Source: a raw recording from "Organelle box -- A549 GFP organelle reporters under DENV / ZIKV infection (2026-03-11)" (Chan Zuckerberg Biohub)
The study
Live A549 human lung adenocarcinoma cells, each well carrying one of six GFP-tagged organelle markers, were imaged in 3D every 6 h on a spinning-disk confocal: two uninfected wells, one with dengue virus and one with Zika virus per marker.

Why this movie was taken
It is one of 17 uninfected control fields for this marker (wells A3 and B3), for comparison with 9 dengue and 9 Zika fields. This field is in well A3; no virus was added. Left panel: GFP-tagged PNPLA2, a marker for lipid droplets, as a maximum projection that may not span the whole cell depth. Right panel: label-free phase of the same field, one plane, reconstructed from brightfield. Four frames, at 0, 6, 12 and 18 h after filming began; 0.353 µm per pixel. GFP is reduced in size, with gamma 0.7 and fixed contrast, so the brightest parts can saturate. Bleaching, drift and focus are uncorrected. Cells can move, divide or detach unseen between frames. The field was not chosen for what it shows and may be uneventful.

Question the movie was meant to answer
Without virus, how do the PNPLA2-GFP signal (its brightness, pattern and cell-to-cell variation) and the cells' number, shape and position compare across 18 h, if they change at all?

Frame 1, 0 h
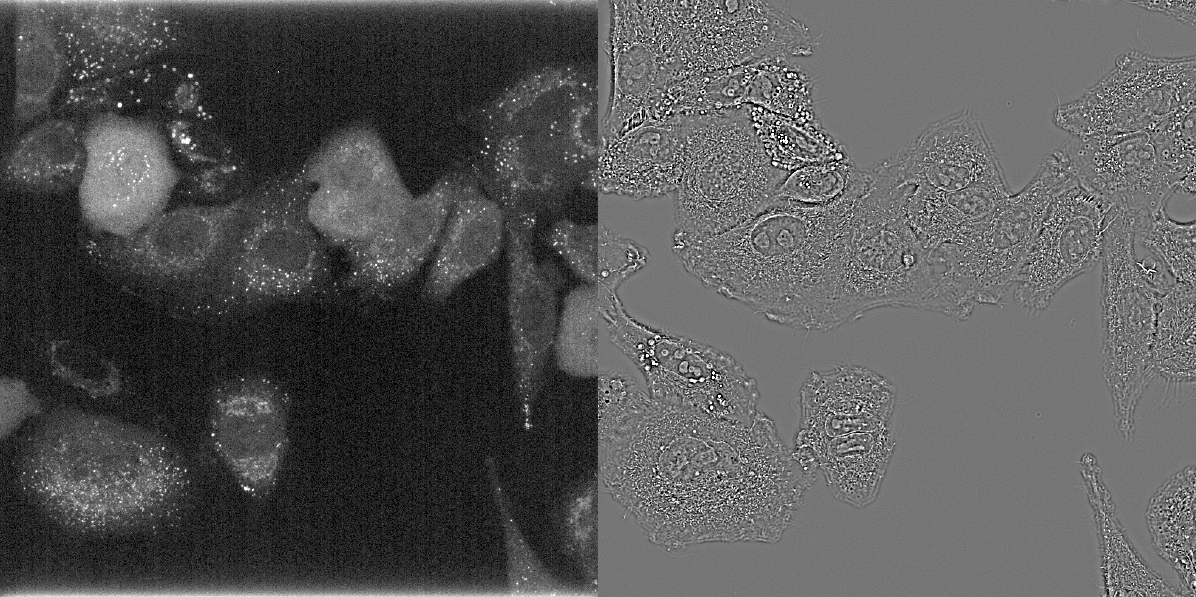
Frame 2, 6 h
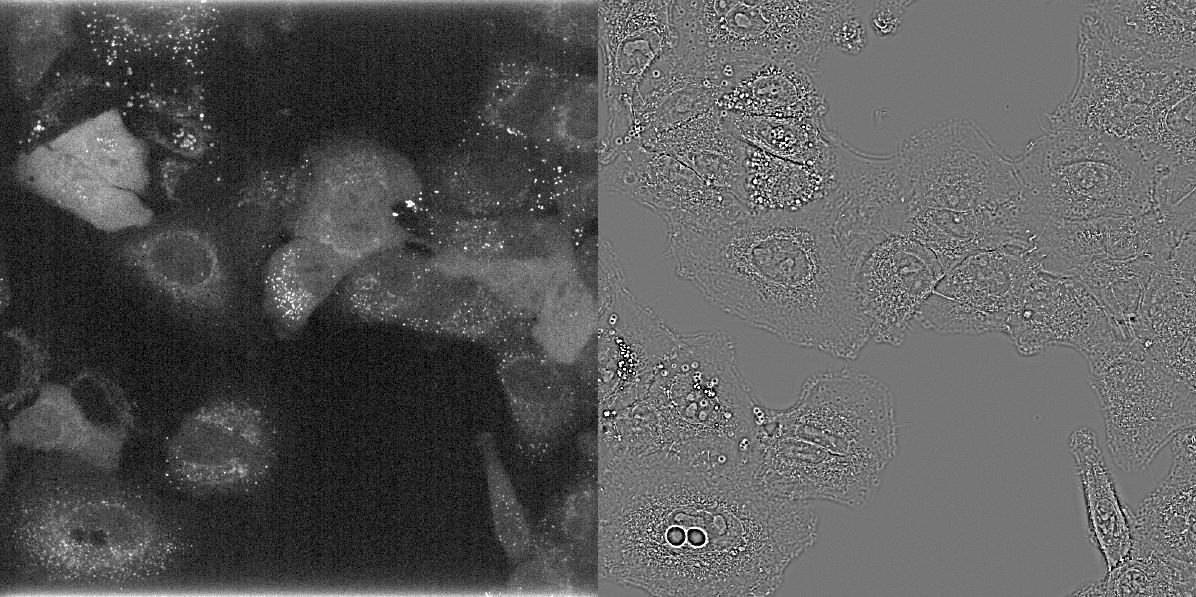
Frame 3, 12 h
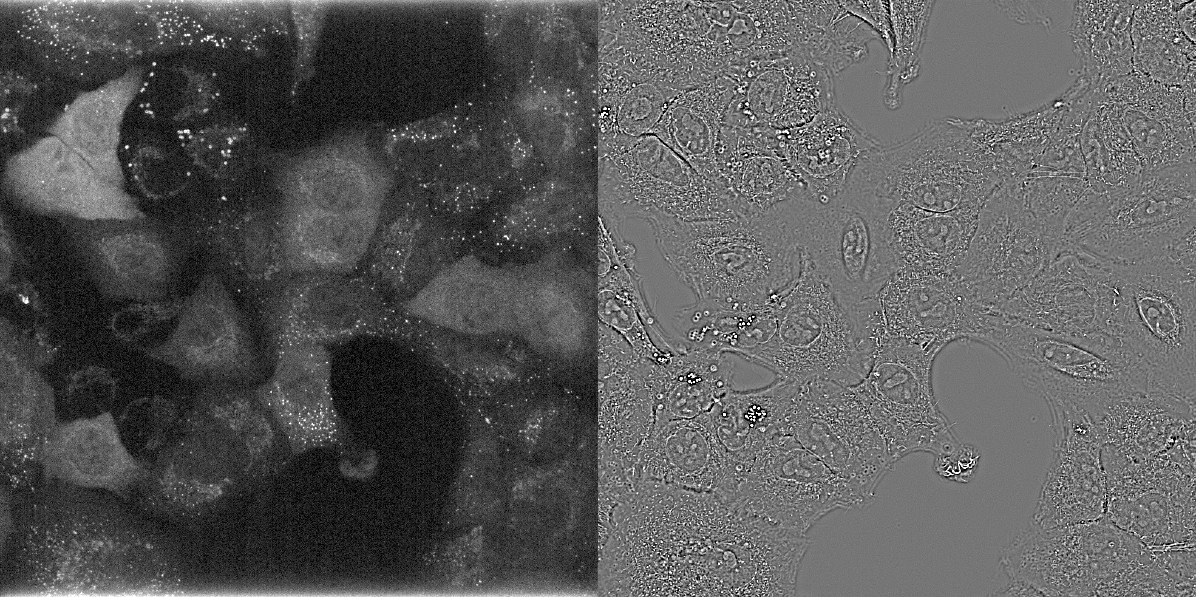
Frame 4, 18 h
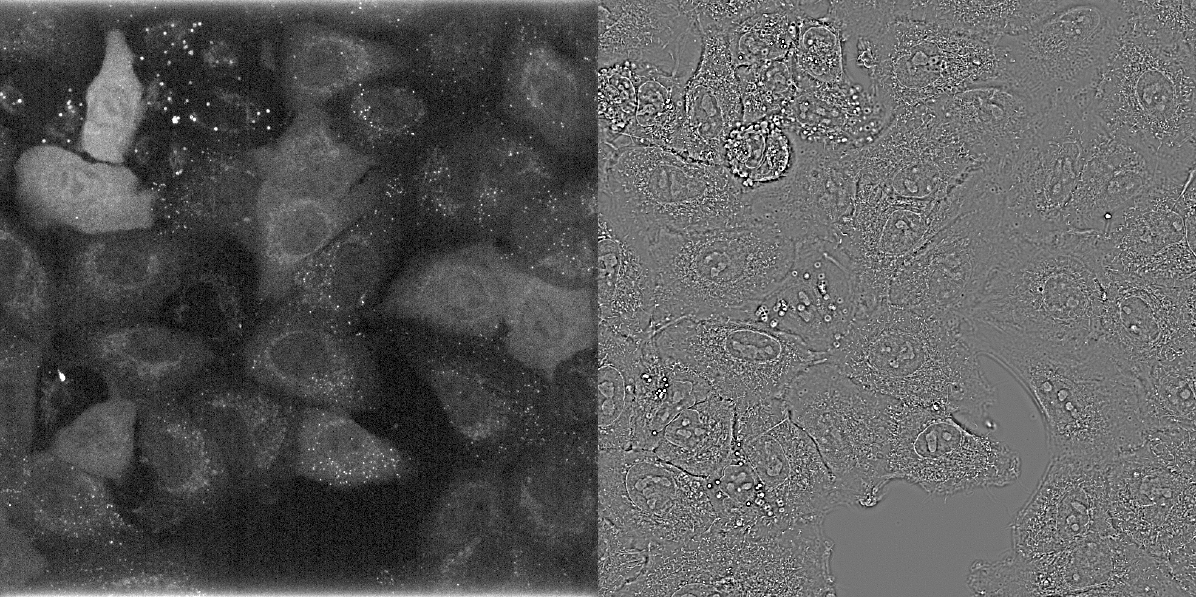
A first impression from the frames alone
The most granule-laden cells are repeatedly the ones with least PNPLA2, showing only a thin perinuclear ring. Seen: in each frame a very dim cell in the lower-left group, reduced in the GFP panel to a thin ring around a dark nucleus, lies where phase shows coarse granules around a nucleus. At 12 h several such ring-only cells lie among granule clusters, while neighbours with diffuse lipase look smoother. This goes beyond granules lacking lipase: the whole-cell PNPLA2 level seems to be low in granular cells. Known: PNPLA2 limits triglyceride breakdown in many cells, so low lipase can favour lipid retention. Inference: a low-lipase state may store more lipid, or a stressed or lysosome-rich state may lower both marker expression and droplet coating. The granules need not be lipid, and tracking between frames is uncertain.

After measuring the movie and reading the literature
In one well, granule-filled cells lack tagged lipase
In two views of one uninfected well, every cell with almost no diffuse signal from the tagged fat-splitting enzyme was packed with coarse granules, but in the other uninfected well the link was absent or reversed, so missing signal does not by itself explain the granules.

The general claim fails its main test: in well B3 field 5, none of seven null scorings is coarsely granular and all seven coarse ones are GFP-positive. What survives is narrower.

In this A3 movie, a few cells show only a thin GFP ring around a dark nucleus, and phase places coarse dark-rimmed granules in the same cells. Measured in the nucleus, over four frames, 16 of 16 near-background scorings are coarse, and none of 76 smooth scorings is near background. The reverse is looser: 16 of 24 coarse scorings are null, and at 6 h only 1 of 5. The lower-left group is consistent (-4.7 to 8.5, against smooth medians of 22-31); the upper-left group is mixed, reaching 51.1. A second A3 field agrees, 5 of 5, but may overlap. The dengue field agrees partly, 3 of 5, with no coarse granules beside its 18 h ring cell. Over everything scored, 24 of 33 null scorings are coarse, but 20 of 44 coarse ones are positive. Labels were visual and unblinded, and cells recur between frames.

The ring deserves separate mention. B3 null cells have a similar ring (3.7-10.3 above background) without coarse granules, so granules do not make it. My reading is that ring-only cells lack the tagged protein and show organelle autofluorescence. That is an inference: no untagged control exists here, and intermediate cells mean the classes are not perfectly separate.

Why such cells are granular in A3 is untested. Transfected ATGL is known to shrink droplets and knockdown to enlarge them (PMC3669214; PMC7316345), so added lipase in expressers could leave untagged cells with parental droplets. B3 speaks against this as a general rule. A few granule-rich tag-null lineages fit better, though lineage was not followed. A stressed or lysosome-rich state is also open, since granules were not stained. Sequestration by droplets does not fit the lower-left cells, whose granules are uncoated (0 of 12 at 12 h), but could contribute in the upper-left, where 4 of 4 at 6 h were coated.

Maximum projection and single-plane phase can misassign granules and GFP between overlapping cells, mainly in the upper-left cluster. They cannot easily make nuclei dark beside bright neighbours in one frame; no averaging was used.

The record has no paper and does not give the construct. What is new is only an unstained, well-dependent co-occurrence. Its use is practical: identify PNPLA2-GFP null cells before scoring droplets. Neutral-lipid stain, PNPLA2 antibody, untagged A549, and the same score in the other marker lines would decide.

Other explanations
1. Added active lipase clears droplets in expressers, so tag-null cells keep parental droplets. For: ATGL transfection lowers droplet number and size (PMC3669214; PMC7316345). Against: 7 of 7 B3 null scorings are not coarse and 20 of 44 coarse scorings are GFP-positive; construct unknown. About 25%.
2. Stressed, senescent or lysosome-rich state lowers expression and makes non-lipid granules. For: lower-left granules have no GFP coat; one 18 h upper-left cell is rounded. Against: most are spread and granular cells are present at all four times. About 15%.
3. Genuinely low endogenous PNPLA2 favouring storage (first reader; needs an endogenous tag or antibody). Against: B3. About 10%.
4. Droplets soak up cytosolic lipase. Against: uncoated lower-left granules. For: coated upper-left granules at 6 h (4 of 4). About 4% overall.
5. Artefact of projection, focus or thickness. Max projection may miss planes and mixes overlapping cells; phase is one plane, so out-of-focus granules are missed and a granule may be assigned to the wrong neighbour. Against it as the whole cause: neighbours in the same frame, in the same projection, are bright, and the nuclei are dark too. About 1% as whole cause; it certainly adds misassignment, chiefly in the crowded upper-left group. No averaging over time was used.

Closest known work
Nearest opened: PMC3669214 (passages read). It states that ATGL transfection colocalises with droplets and decreases triglyceride, droplet number and size, and that siRNA gives larger droplets; its own experiments use GFP fusions in oleate-fed, stained HeLa. Same: tagged lipase and droplet load in single cultured cells. Differs: deliberate transfection, another cell line, lipid stain.
PMC7316345 (passages read): wild-type ATGL degrades droplets in Lunet cells, mutants do not, by flow cytometry. Same direction; different cells and method.
PMC13539429 (abstract only): Drosophila border cells, overexpression depletes droplets, loss enlarges them.
PMC5832925 (a background passage only): HILPDA inhibits ATGL; not tested here.
Left as new: only an unstained, well-dependent co-occurrence of tag-null signal and coarse granules in A549; no mechanism.

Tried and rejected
Hessian, template and threshold granule detectors missed clear granules or marked nucleoli. A ring-verified DoG found visible clusters but under-detects (0-2 granules in several visually coarse cells), so coarse labels are visual. The fine-granule control set came out empty, so that control does not count. Local GFP rank at clusters was diluted: in A3 field 7, 0 of 7 clusters fell below 0.25, and both ZIKV clusters ranked high, 0.82 and 0.94. Three surface-blebbing cells (B3 field 2) and two rounded or blebbing ones (ZIKV) were left out; their GFP is normal or high, 25-73, so counting them as coarse would weaken the link. Contrast script failed in a check, rerun in a check. Frames 2 and 4 of main and frames of three other fields were added in a check on review; they weakened the general claim. One smooth null scoring in DENV 18 h (317,513) may not sit on a nucleus.

